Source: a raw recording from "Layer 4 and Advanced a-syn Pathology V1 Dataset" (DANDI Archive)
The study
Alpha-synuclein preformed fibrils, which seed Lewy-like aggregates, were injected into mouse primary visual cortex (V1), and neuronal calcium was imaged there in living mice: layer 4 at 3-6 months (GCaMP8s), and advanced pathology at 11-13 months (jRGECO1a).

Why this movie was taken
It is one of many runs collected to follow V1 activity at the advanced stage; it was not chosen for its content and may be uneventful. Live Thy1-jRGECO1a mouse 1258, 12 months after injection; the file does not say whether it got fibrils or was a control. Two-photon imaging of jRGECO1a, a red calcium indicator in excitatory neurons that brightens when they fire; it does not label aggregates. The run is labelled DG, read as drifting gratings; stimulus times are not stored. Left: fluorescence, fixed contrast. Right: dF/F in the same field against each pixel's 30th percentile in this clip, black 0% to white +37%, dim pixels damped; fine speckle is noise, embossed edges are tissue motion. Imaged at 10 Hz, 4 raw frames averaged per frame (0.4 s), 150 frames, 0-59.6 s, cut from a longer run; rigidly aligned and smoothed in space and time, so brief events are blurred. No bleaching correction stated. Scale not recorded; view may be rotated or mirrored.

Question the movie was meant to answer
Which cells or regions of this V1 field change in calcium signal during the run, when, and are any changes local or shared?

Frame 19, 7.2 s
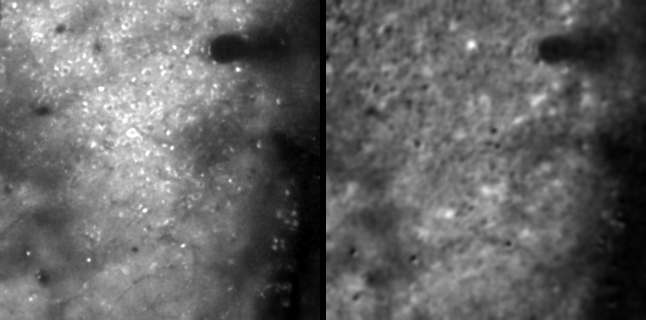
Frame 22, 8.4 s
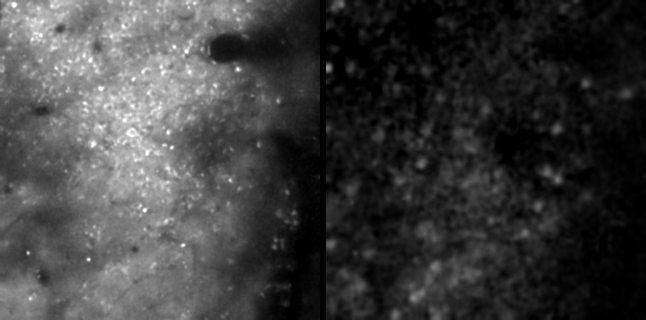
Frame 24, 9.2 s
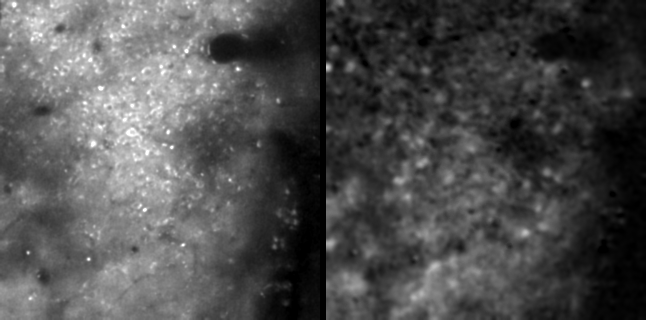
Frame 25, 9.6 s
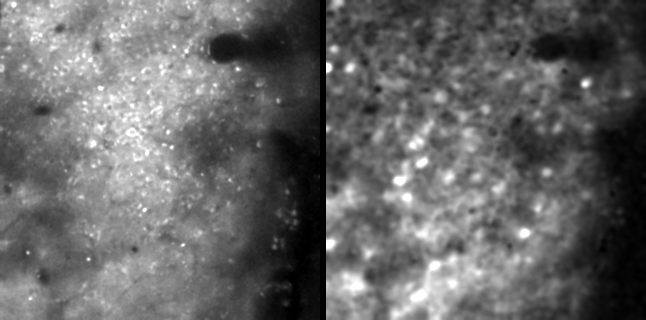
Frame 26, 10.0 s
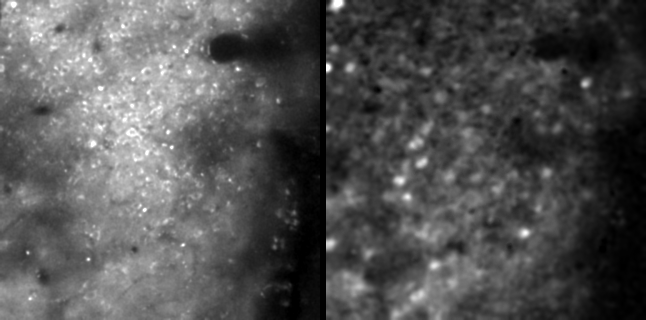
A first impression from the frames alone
The upper-field neuropil has its own response about half a 4 s cycle after the lower-field waves, including cycles without a wave. Seen: background rises that are even or favour the upper field recur near 6.0-6.4, 13.2, 18.0, 22.0, 25.6, 34.4, 38.0-38.4, 42.0, 46.4, 54.4 and 58.0 s. Taking the 36, 40 and 44 s wave onsets as the beat, most fall about 1.2-2.4 s into a 4 s cycle, while lower-field waves start near the beat. The notes read many of these rises as recovery from an undershoot. Similar rises at 6.4, 22.0 and 58.0 s have no wave in the preceding 2-3 s, so recovery cannot explain them all. Inference: two territories or populations may be driven in alternation, for example by the two halves of a stimulus/blank cycle, by different retinotopic positions, or by rebound after inhibition. The trough after a wave may then be partly the gap between two responses.

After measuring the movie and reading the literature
Late upper-field rises are mostly recovery after waves
In this mouse's visual cortex, the background glow in the upper part of the view rises between strong surges in the lower part, but most of these rises come while the whole view recovers from a surge, and this one-minute clip cannot show that the upper part is driven separately.

The test that matters went against a separate upper-field response in this movie. If waves, their after-effects and correlated noise are simulated with no other clock, the 4 s structure left in wave-free stretches is not exceptional (p 0.055-0.19). Folding on real stimulus times, the full run, retinotopic maps and monitor-off runs were not available.

The rises themselves are there. Upper dF/F exceeds lower at 10 of 11 listed times, clearly at 7. They sit on a mostly shared signal: one component carries 79% of neuropil variance, and a smooth upper-lower gradient 12-14%.

Seven of the 11 come 1.8-3.2 s after a wave, when both regions climb out of a shared dip. Over two movies, 16 such rises lag waves by 2.30 +/- 0.32 s. The three rises said to have no recent wave each come 1.2-1.3 s before the next one. Half-cycle alternation fails: the regions differ by 0.73 s at 4 s, CI 0.18-1.28.

A 4 s modulation appears in all six movies, three mice, though in this one the field mean is strongest at 2.6 s and the gradient at 7.2 s. That this clock is the stimulus is inferred.

Some evidence still points to an extra response. The upper residual after removing waves peaks at 4.0 s (p 0.04-0.05; 0.15 with a longer kernel). Wave-free cell onsets bunch late (67 onsets, R 0.33). In run 709 of the same mouse, the non-wave region beats the wave-only null (p 0.006-0.024). But 709's rebound is largely additive, its 4 s phase is unreliable across cycles and its field could not be matched, and its wave-free maxima come earlier: 0 of 5 at or after phase 3.0, against 4 of 6 here. The other four movies show almost no phase difference.

Could processing produce it? Averaging and smoothing blur timing but cannot create a 4 s beat. I measured the fluorescence panel after undoing its display scaling, since the dF/F panel carries the bleaching trend. The 60 s excerpt matters most: about 14 cycles, 6 without a wave, and unseen waves before it starts. Block averages also mix neuropil with out-of-focus cells. The shared dip follows image sharpness, so part of it could be optical; the upper-lower difference does not.

I favour wave recovery with weak upper participation (about 50%), then an extra clocked upper response (35%), with alternating territories at 10%. Coherent grating-driven neuropil is known (PMC5519560). No claim extends beyond mouse 1258 at 12 months, and none concerns pathology.

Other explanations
1. Clock-locked upper response beyond recovery (35%). For and against as above; also upper peaks at 0.8, 4.4 and 6.4 s precede the first wave of the clip, though earlier waves are not visible. Isolated upper peaks number only 4 here (p 0.11) and 5 in 709 (p 0.17).
2. Alternating territories half a cycle apart (10%). Against: 0.73 s shift; 79% shared signal.
3. Retinotopic or eye-position difference, or on/off responses: forms of 1 or 2. Fits the smooth gradient. No map, eye record or stimulus times, so untestable.
4. Lead-in to the coming wave. For: 3 of 3 rises called wave-free precede a wave by 1.2-1.3 s. Against: 13.6 and 48.8 s do not.
5. Stimulus-light leak. Against here: change scales with brightness, intercepts -1.4 and -6.7 raw units. In 709 the rebound is largely additive (65 raw units), so leak or out-of-focus light is open there.
6. Motion, focus or blood volume. Upper-minus-lower does not follow sharpness, but the shared dip does, so an optical or blood-volume part of the dip is not excluded.

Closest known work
Nearest: PMC5519560 (opened, passages), two-photon neuropil responses to gratings in mouse V1. Same: grating-driven neuropil that is strongly coherent across the field. Differs: OGB/GCaMP6s, and the passages read describe no territory with its own timing. What is left as new is only the upper-lower timing difference between waves, and that is not established as a separate drive.

PMC4537103 (opened, passages): a flashed grating evokes an early and a long-delayed response in V1. Same: late second rise. Differs: single cells, the same cells reactivated, not a neighbouring region.

PMC8643497 (opened, passages): fibril-seeded mice with raised activity and whisking correlations in somatosensory cortex. Differs: area and indicator; this mouse's injection is unknown.

PMC5370321 (opened, passages): retinotopic colour bias in V1; no timing result.

PMC5550430 (not opened, abstract): V1 interictal events as standing waves; a lead for the waves only.

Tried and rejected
Half-cycle alternation (0.73 s shift). The 6.4, 22 and 58 s rises as clean wave-free evidence (each precedes a wave). Segment-shift test, superseded by the wave-only null. Non-wave-cell phase test (R 0.36, p 0.003), biased because cells were chosen for silence during waves. Lower-cell wave-free onsets show little phase preference (18 onsets, R 0.11; upper 38, R 0.35). Matching 709's field to this one failed (best 0.17). In-plane motion, focus and added light as cause of the upper-lower difference here.

Needed but not possible: folding on true stimulus times, the full 150 s run, retinotopic maps, monitor-off runs. Checks used wrong paper ids.

